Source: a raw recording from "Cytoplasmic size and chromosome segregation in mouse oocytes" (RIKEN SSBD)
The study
The authors halve or double the cytoplasm of mouse oocytes, film controls alongside, and ask whether cytoplasmic size affects the spindle, which has no centrosomes, and chromosome segregation in meiosis I.

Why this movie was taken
It is one of many recordings made to compare oocytes of different cytoplasmic size. Whether this oocyte was halved, doubled or a control was not recorded, nor was the stage at the first frame. Left panel: confocal fluorescence, a maximum projection of 11 planes 4 µm apart, so depth is lost. The archive names no markers: green (EGFP channel) is probably spindle microtubules and magenta (mCherry channel) probably chromosomes, both inferred. Right panel: transmitted light, middle plane only. 0.119 µm per pixel; each field is 53 µm wide. 200 frames, about 5.03 min apart, from 0 to 1000 min. Smoothed, gamma 0.8, one fixed contrast per channel, so a weak channel can show mostly background; bleaching is uncorrected. Black frames are 17 frames missing from this copy. Jumps of the whole field are probably the microscope re-centring. The recording was not chosen for what it shows and may be uneventful.

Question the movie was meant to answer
How do the spindle and chromosomes behave over time in this oocyte, for comparison between oocytes with different amounts of cytoplasm?

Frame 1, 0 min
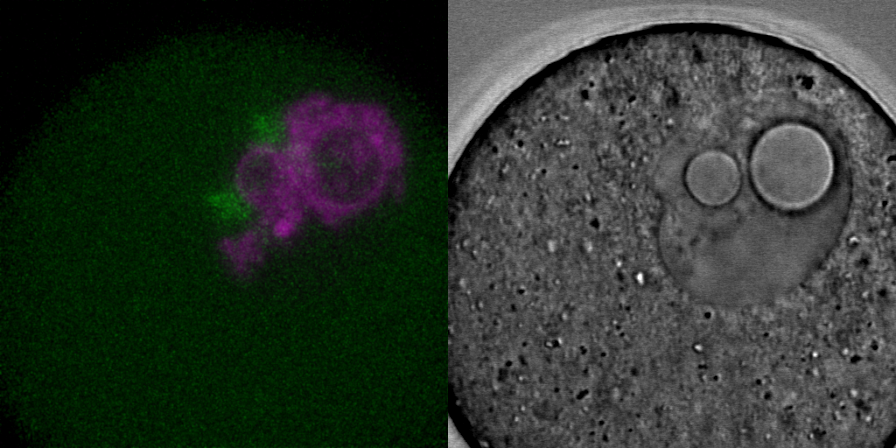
This is a mouse oocyte in meiosis I. Its large nucleus, the germinal vesicle, holds paired homologous chromosomes while the cell waits in prophase arrest. Normally, Cdk1 activation dissolves the nuclear envelope. Microtubules from many acentriolar organizing centres (MTOCs) and around the chromosomes then build a barrel-shaped spindle without centrosomes. The spindle moves to the cortex, and homologues separate into the egg and a small polar body. The experiment asks whether cytoplasmic volume, which sets the supply and dilution of spindle components and regulators, changes this assembly or its fidelity.

The oocyte still has its germinal vesicle, a smooth area roughly 23 µm across, off-centre in granular cytoplasm and containing two nucleolus-like bodies. Chromatin (inferred marker) wraps both bodies, with clumps beyond, resembling the surrounded-nucleolus arrangement known from fully grown, competent oocytes. Two microtubule-rich foci, probably MTOCs, sit along one side of the nucleus, near where its outline is notched. There is no spindle. The envelope looks sharp on the far side but indistinct near the foci, so breakdown may be close, though one frame cannot show that. The visible arc suggests a cell about 60 µm wide, small for a full-grown oocyte and compatible with halving, but this plane may miss the equator.

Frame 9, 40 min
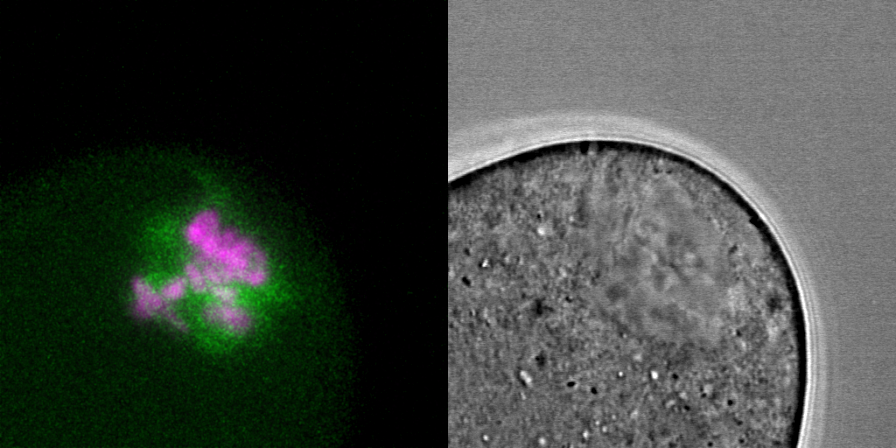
The oocyte has entered meiosis I. At 10 min the germinal vesicle's outline can still be traced, though both nucleolus-like bodies are losing contrast and the MTOC foci have spread into a band along the notched side. By 15 min nucleus and bodies are gone, so envelope breakdown is completed between 10 and 15 min, probably driven by rising Cdk1 activity. A mottled, granule-poor patch still marks where the nucleoplasm mixed with cytoplasm. The chromatin, which briefly keeps a clump around the former large body, condenses into brighter clumps.

Microtubules follow more slowly. Only a few faint foci flank the chromatin from 15 to 25 min; by 35–40 min stronger signal surrounds the clumps and fills the gaps between them. In other mouse oocytes, Ran-GTP around chromatin and Cdk1-activated MTOCs drive this growth. There are no poles or aligned chromosomes yet.

Just after breakdown the cell also stretches, tapering with an indented flank at 20 min before its end rounds up. Cortical contraction or mechanical relaxation could do this; nothing in the movie reports the cause.

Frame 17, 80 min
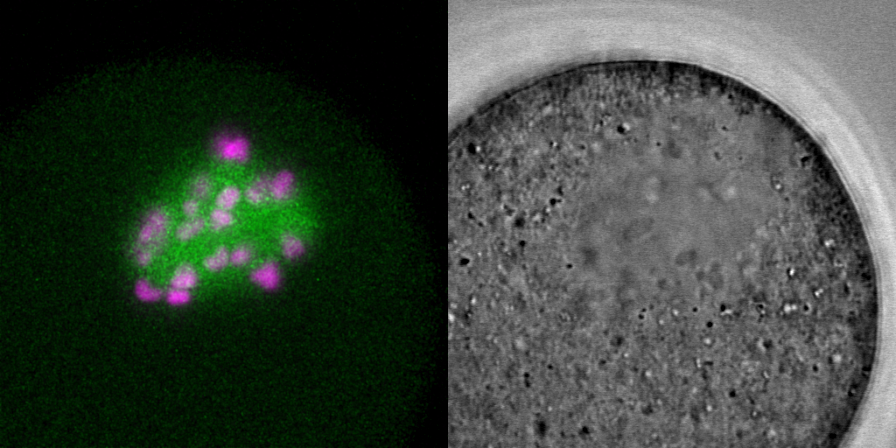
The oocyte is in prometaphase I, building a microtubule mass among its chromosomes before it has recognisable poles. From 40 to 55 min the chromatin clumps loosen, and by 80 min they have resolved into about 17 compact bodies. These are probably bivalents, since a mouse oocyte has 20 and some would overlap in projection. They spread from roughly 16 to 21 µm across as the microtubule signal merges from patches around the clumps into a continuous mass.

Many bivalents now lie along the edge of this mass, including one outlier present since 55 min. Those that appear inside may sit on its upper or lower surface. In other mouse oocytes, microtubules and motors push chromosomes outward onto such a ball before they congress, which fits here, though depth is lost. The mass is slightly elongated, but bipolarity is not established.

Granular organelles remain largely excluded from the assembly zone, which becomes smoother. The visible cortex is now a broad, regular arc, so the earlier deformation was transient.

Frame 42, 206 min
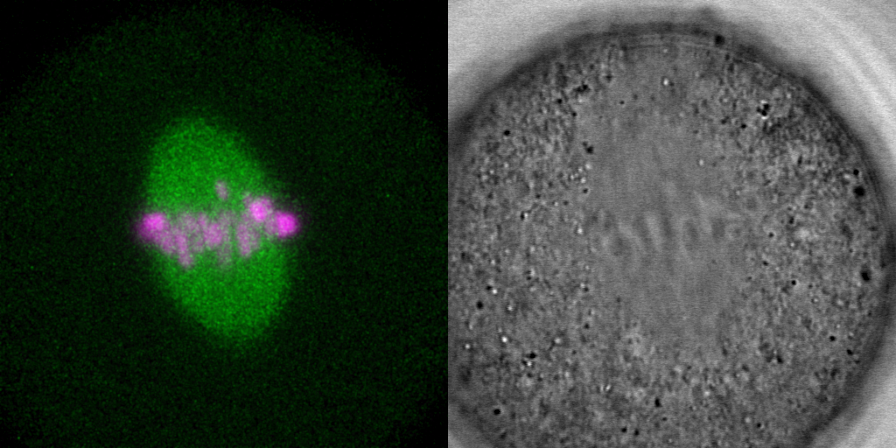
The oocyte has made its spindle bipolar and gathered its bivalents near the equator, reaching late prometaphase or early metaphase I. The microtubule mass lengthens to about 30 µm by 121 min, with bivalents still strewn along it; sorting by motors such as kinesin-5, known from other mouse oocytes, could drive this. Length then falls only slightly, to about 27 µm, so congression follows elongation.

From 141 min many bivalents are drawn out along the spindle axis, also as streaks in transmitted light, suggesting that homologous kinetochores are being pulled toward opposite poles. They converge gradually, then tighten into a plate between 186 and 206 min, with one body still slightly off it. Chiasmata probably hold homologues together; none visibly separate.

The spindle axis turns roughly 60°, though the whole oocyte may have rotated. The cytoplasmic outline stays about 60 µm wide, yet from about 156 min the cortex blurs in transmitted light and sharp organelles retreat to a disc about 26 µm in radius, while the bivalents stay in focus. The plane that follows them has therefore left the equator. Treating the cell as a sphere puts the chromosomes about 14 µm from its centre, against about 10 µm earlier. So the spindle may be moving toward the upper or lower cortex, which a projection hides. A 60-µm cell makes halving plausible but unproven.

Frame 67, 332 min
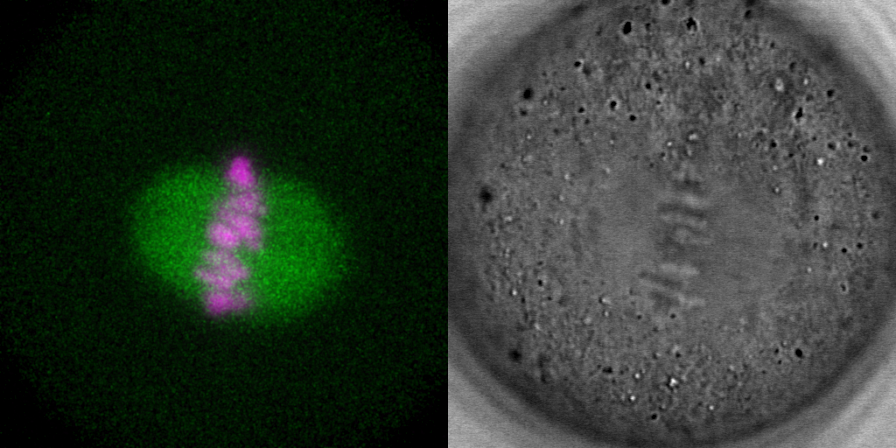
The oocyte stays in prometaphase to metaphase I, still correcting its alignment, so the plate at 206 min was not settled. By 226 min one bivalent lies several micrometres poleward of the equator at the spindle edge; by 246 min the outermost bodies are closer to the plate. Bivalents scatter more widely at 271 min, single ones protrude at 291 and 312 min, and by 332 min the array is compact again. Such excursions probably reflect unstable kinetochore attachments being released and remade, as known from other mouse oocytes, although spindle tilt could exaggerate the spread in projection. Homologues show no lasting separation, so anaphase has not begun.

The spindle becomes slightly shorter, from about 27 to 25 µm, or merely tilts. Its axis swings steadily by roughly 60°, possibly with the whole oocyte.

The spindle looks central only in projection. The cytoplasmic outline stays about 60 µm across, but sharp organelles now fill a disc only about 23–24 µm in radius around bivalents that remain in focus. In a sphere of this size that puts the chromosomes about 18 µm from the centre, leaving the spindle's flank only some 3–4 µm under the upper or lower cortex. Gradual migration, as actin drives in other mouse oocytes, probably explains this; rolling alone would not change the distance from the centre. The estimate assumes a spherical cell and a focal plane at the chromosomes.

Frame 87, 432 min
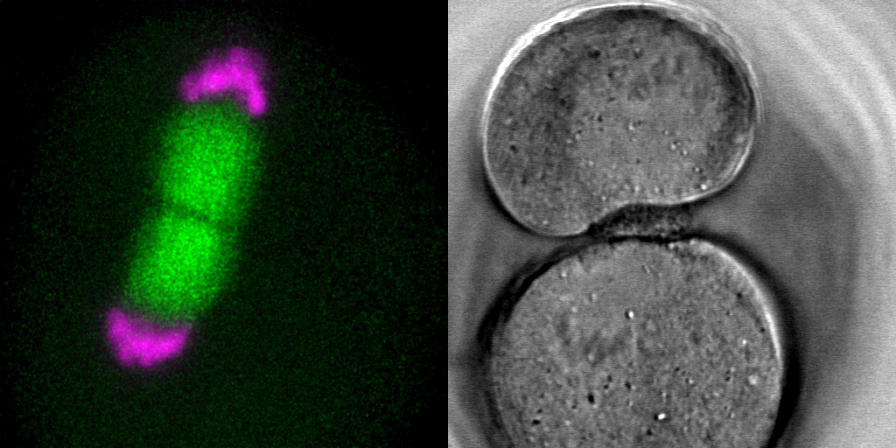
The oocyte has completed anaphase I and is pushing out a polar body through the cortex that faces up or down the viewing axis. Outlying bivalents sit off the plate from 347 to 397 min, so alignment was probably still imperfect just before anaphase. Homologues are still together at 407 min. By 412 min they form two sets about 9 µm apart, reaching 23 µm at 417 min and 32 µm at 432 min, probably after APC/C activation lets separase cut arm cohesin. One chromosome lags midway between the sets at the spindle edge at 412 min, trails its set at 417 min and then joins it. The two sets carry similar chromatin signal, within about 5% at 412–427 min. That argues against gross imbalance but cannot exclude a single misplaced chromosome.

At 417 min the plane that lay inside the cytoplasm 5 min before cuts two lobes about 20 µm wide, each holding one set, with the broad, blurred cell body around them. The surface has thus bulged over both halves of a spindle lying nearly flat beneath it. In other mouse oocytes, a cortical spindle that is not perpendicular to the surface furrows only the nearer membrane, at its midzone (PMC6168559), which fits here. The lobes widen to 32–34 µm by 432 min, joined by a bridge about 11–13 µm wide. Their similar size reflects a shallow section, not equal volumes.

The spindle narrows from about 17 to 10 µm while its midzone signal strengthens, probably through bundling; the thin central gap may be dense antiparallel overlap excluding the marker. Abscission is not visible.

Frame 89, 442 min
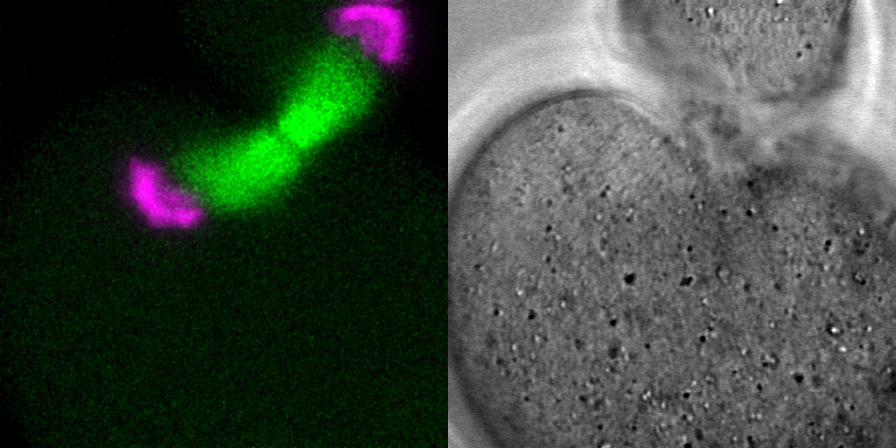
The oocyte is in late anaphase to telophase I, and cytokinesis is squeezing the central spindle. Microtubules at the midzone narrow from roughly 7–8 µm at 432–437 min to about 5 µm at 442 min, while their signal becomes concentrated beside the central gap and fades toward the chromosomes. This probably reflects an actomyosin ring gathering antiparallel bundles into a future midbody. The bridge persists, without visible abscission.

The chromosome sets stay about 32–33 µm apart, so elongation has paused, and both remain compact crescents with no laggard between them. The spindle bends by about 25° at the waist and its axis swings about 35°, probably because the daughters are shifting around the bridge.

The plane now cuts much more of the egg, which fills most of the field and dips beside the bridge, while its sister remains a far smaller lobe. The egg is probably rolling so that the polar body comes round to its side, exposing an inequality that the shallow section at 432 min concealed.

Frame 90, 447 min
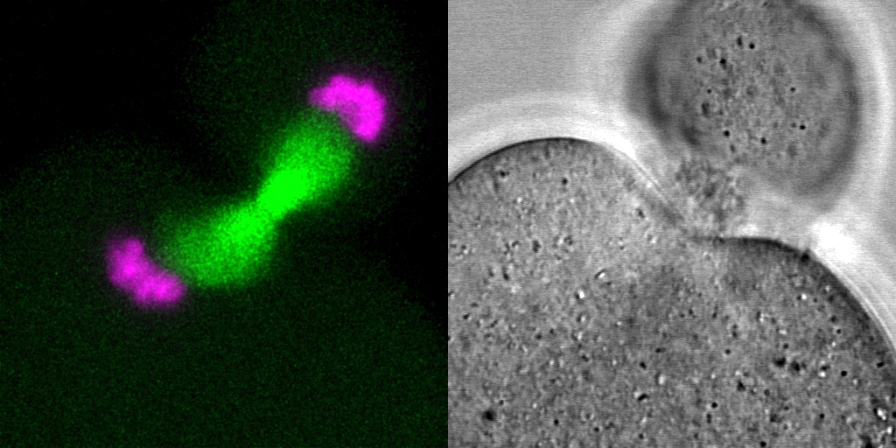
The oocyte continues cytokinesis, and the division is clearly asymmetric. With more of the polar body in view, it is a rounded cell about 26 µm wide in this plane and about 29 µm in the projected cytoplasmic signal, holding one chromosome set, while its sister spans at least the 53-µm field. It is large for a polar body. The spindle had lain nearly flat beneath the cortex, so the part of the surface that bulged out may have been broad.

The larger cell's cortex now meets the junction in a sharp cleft, probably because the furrow has deepened or entered the plane. A granular patch about 8 µm wide lies there, perhaps bridge cytoplasm or blebbed membrane; abscission is not evident.

Midzone microtubules concentrate further, most strongly on the polar-body side, and the central gap becomes less distinct, consistent with continued bundling toward a midbody. The waist narrows slightly to roughly 4 µm and the compact chromosome sets stay about 32 µm apart, so tightening has slowed and elongation remains paused.

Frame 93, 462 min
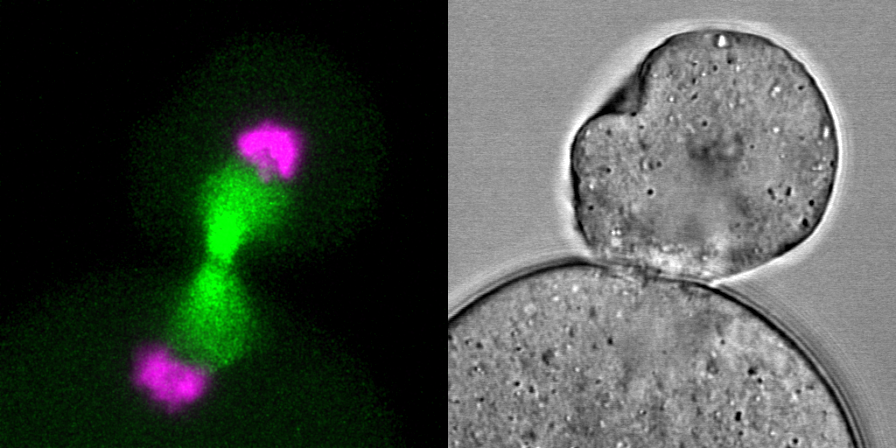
The oocyte is settling its polar body onto its surface as cytokinesis nears completion. The polar body, now in focus, measures about 28–30 µm across beside an egg of about 57–60 µm. Treated as spheres, it holds roughly a tenth of the combined volume and the two together match the original 60-µm cell, so little volume has been lost. That is a large share for a polar body. Spindle length takes up more of a small cell, which could contribute, but nothing here tests it.

The cleft opens into a smooth egg cortex, against which the polar body flattens over about 15 µm. The granular patch spreads along this contact, then appears folded into the polar body's base, perhaps as retracting blebs. The polar body's surface ruffles at 457 min and notches by 462 min, suggesting continued cortical contractility.

The central spindle narrows to about 3.5 µm, and its central gap is distinct again, so its earlier fading was probably temporary or optical; it fits a midbody's dense overlap. Chromosome separation falls from about 32 to 30 µm while the axis swings roughly 30°, so tilt or compression could explain the shortening. Abscission remains unproven.

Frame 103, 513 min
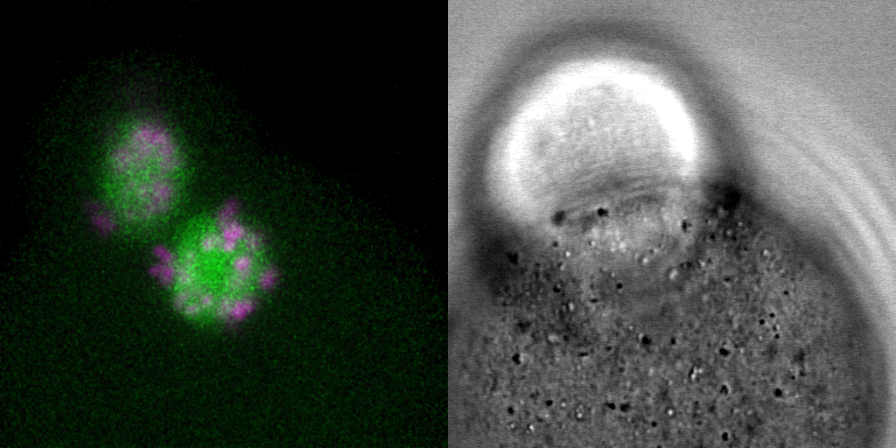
The egg is passing from meiosis I into meiosis II, dismantling the old spindle and starting a new one with no visible return to an interphase nucleus. Its central spindle thins to a pointed, interrupted waist by 487 min, and the link is no longer visible at 503 min. This suggests late midbody remodelling, but does not prove abscission.

The egg's chromosome set loosens first, by 487 min. By 503–513 min separate bodies, probably dyads held by centromeric cohesin, lie on and around a round microtubule mass about 12 µm across. This resembles prometaphase II, probably driven by renewed Cdk1 activity; poles are not evident.

The polar body's chromatin loosens later, mingling with its own microtubules by 513 min. Its large share of cytoplasm may support this assembly.

The polar body rounds, losing its notch, then overlaps the egg. The two sets' apparent spacing falls from 28 to 14 µm, probably largely through tilting in projection; focus shift may also contribute to the dimming.

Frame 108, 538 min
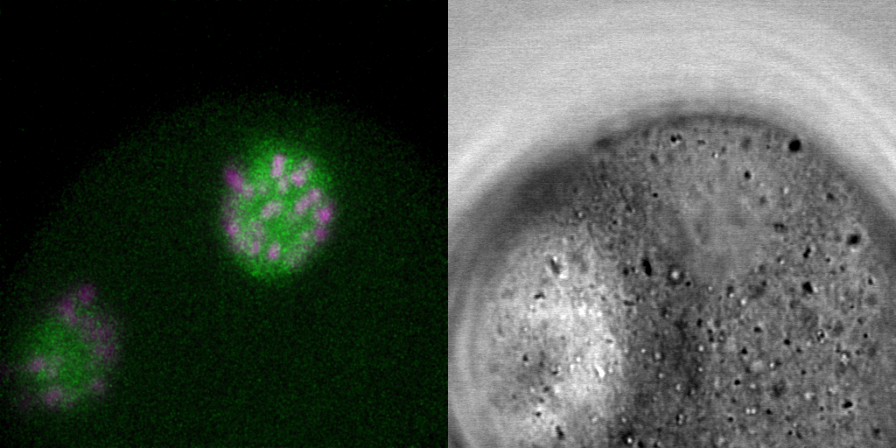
The egg continues building its meiosis II spindle in prometaphase II, without a clear metaphase plate. Its microtubule mass grows from a ball about 12–13 µm across to an oval roughly 16 × 13 µm, and a granule-poor zone now surrounds it near the cortex. About 15 distinct chromatin bodies, probably dyads, change from mostly rimming the mass to lying across it, several as short rods with similar orientation. That fits early bipolar sorting and kinetochore attachment, though rotation could expose a different face; focused poles are not evident.

The polar body's chromatin and microtubules stretch into a diffuse array over 20 µm long by 528 min, then appear compact at 538 min. This probably reflects an unstable assembly or one turning end-on.

The polar body rolls around the egg and overlaps it in this view. The two sets' spacing returns from 12–14 to about 30 µm, supporting tilt as the main cause of the earlier shortening. Their boundary is blurred by 538 min, so separation by abscission remains unproven.

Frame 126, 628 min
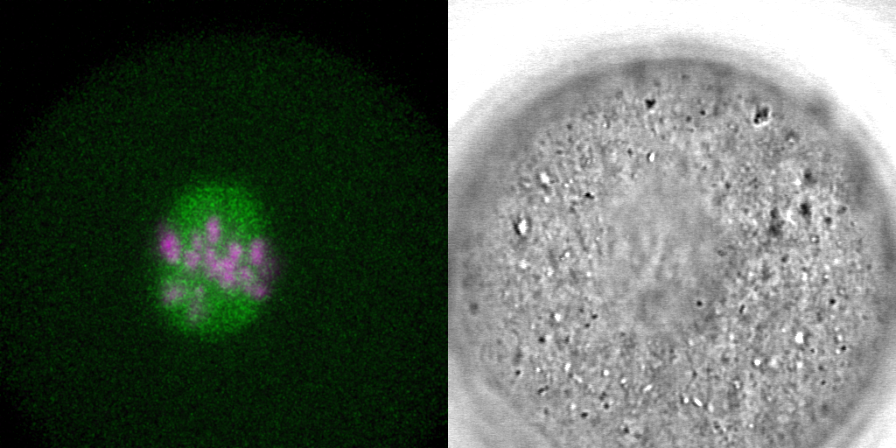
The egg has turned its microtubule mass into a bipolar meiosis II spindle and is in late prometaphase II, with a recognisable but unsettled plate. Chromatin bodies, probably dyads, are scattered at 553 min and gather into an oblique equatorial band by 598 min, leaving chromosome-free microtubule caps on both sides with broad ends. Meanwhile the mass lengthens from about 16–17 to 18–20 µm at a width of 12–13 µm, probably through sliding and sorting of antiparallel microtubules. The band loosens at 613 min and regroups by 628 min, with a fainter pair about 5 µm off it. As in meiosis I, error correction could cause these excursions, or tilt could exaggerate them.

The spindle is shorter than its meiosis I predecessor, which was about 25–27 µm long. Its gap from the visible cortex widens from roughly 5 to 14 µm, mostly after 598 min, but the cortex blurs at the same time and sharp organelles shrink to a smaller disc. Allowing for that depth, the chromosomes stay about 15–18 µm from the egg's centre, so the egg probably rolled and turned its spindle toward the upper or lower surface; inward movement is not supported. The polar body is out of view from 553 min, so its fate and abscission cannot be judged.

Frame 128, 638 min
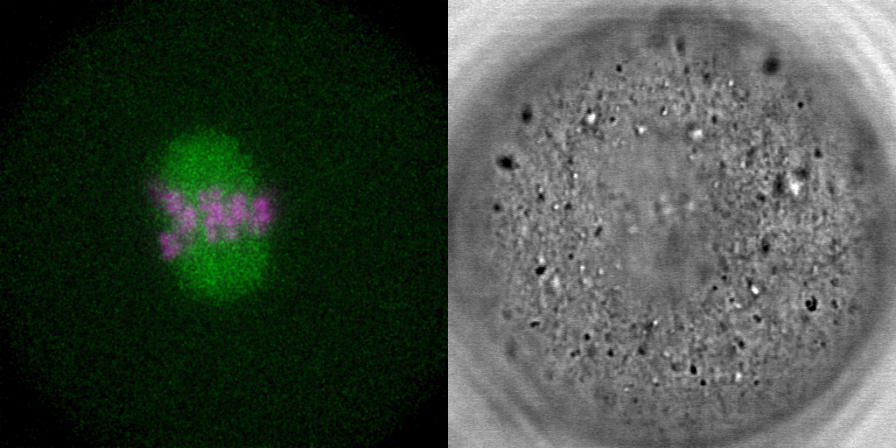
The egg tightens its dyads into a clearer metaphase II plate but has not finished aligning them. At 633 min most bodies (probably dyads) form a band about 4 µm thick across the spindle, matched by a row of granules within its organelle-poor zone in transmitted light. One edge stays splayed, with a body about 4 µm poleward. By 638 min that body is nearer the band, another sits slightly off toward the other pole, and the rest thickens to about 6 µm. This fits kinetochore attachments still being balanced and corrected, though slight tilt could explain the thickening. Sister chromatids do not visibly separate.

The spindle measures about 20–21 µm by 12–13 µm with broad caps, so its bipolar shape is holding.

The spindle is central only in projection. The egg's cytoplasmic outline is still about 57–58 µm across, but its cortex is blurred and sharp organelles fill a disc only about 20 µm in radius at the spindle's depth. In a sphere this places the chromosomes about 20 µm from the centre, with the spindle's flank within a few micrometres of the upper or lower cortex, the subcortical position usual for mouse eggs.

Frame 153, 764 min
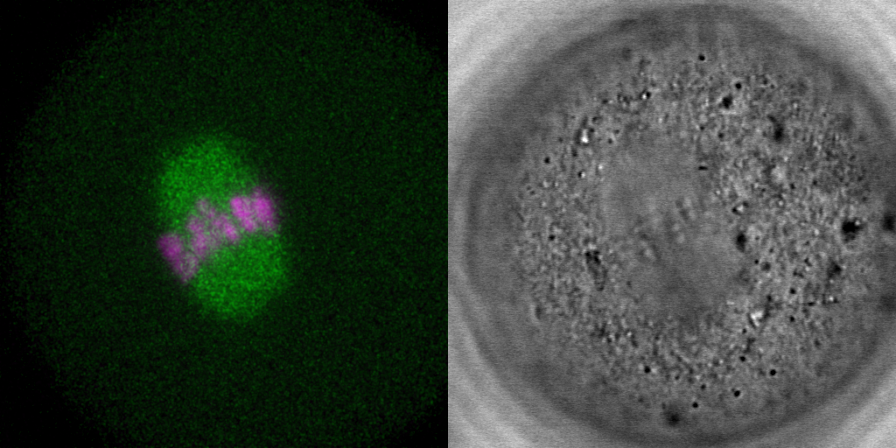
The egg is holding in metaphase II with its plate still imperfect, more than five hours after anaphase I. The spindle stays bipolar and chromosomes occupy its middle throughout, but individual bodies (probably dyads) keep leaving the band. A cluster at one edge sits several micrometres off toward one pole at 658–678 min, fainter bodies lie toward the other at 704–724 min, and the band breaks into a zigzag at 744 min before regrouping into an oblique, wavy plate. Unstable kinetochore attachments, or a warped plate seen while the spindle turns, could explain this. Sister chromatids do not visibly separate, as expected if Emi2 restrains the APC/C, the arrest known from other mouse eggs.

The spindle lengthens slightly, by about 2 µm to 21–22 µm, perhaps through further microtubule sliding or reduced tilt. Its axis swings roughly 40° by 704–724 min, then partly back. The cortex stays blurred around a spindle that remains in focus, and the estimated distance of the chromosomes from the egg's centre holds at about 19–21 µm, so the spindle probably keeps its place beneath the upper or lower cortex.

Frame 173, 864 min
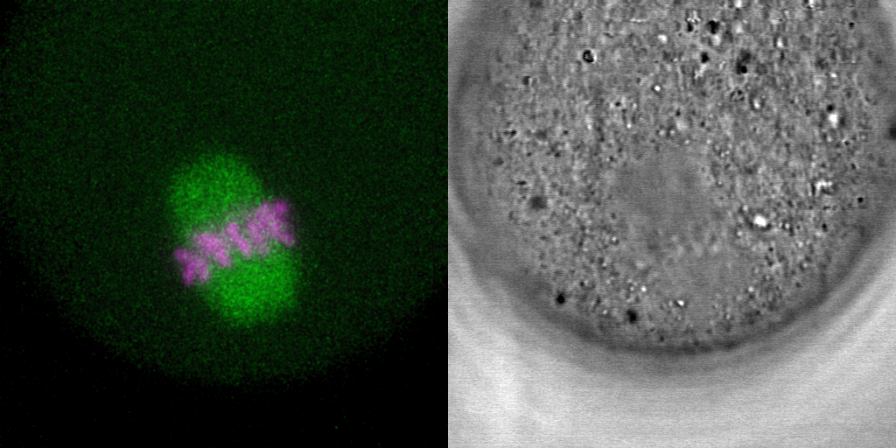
The egg stays in metaphase II, and it probably rolls so that its cortical spindle comes round toward the side of the cell. One pole's gap from the visible cortex falls from about 13 µm at 799 min to 10 µm at 829 min, 5 µm at 849 min and 3 µm at 864 min, with that pole pointing at the surface. Yet sharp organelles spread outward over the same period, as if the plane were moving back toward the equator, and the estimated distance of the chromosomes from the egg's centre hardly changes, at about 20–21 µm. That favours rolling over active transport. Actin-driven movement, known from other mouse oocytes, is therefore not needed to explain the approach.

The dyads form a fairly regular band at 799–829 min, spread to roughly 8–10 µm along the axis with outliers at one edge at 849 min, then regroup by 864 min. Tilt or attachment correction could explain this; regrouping rules against anaphase II. The spindle remains bipolar, about 20–23 µm long.

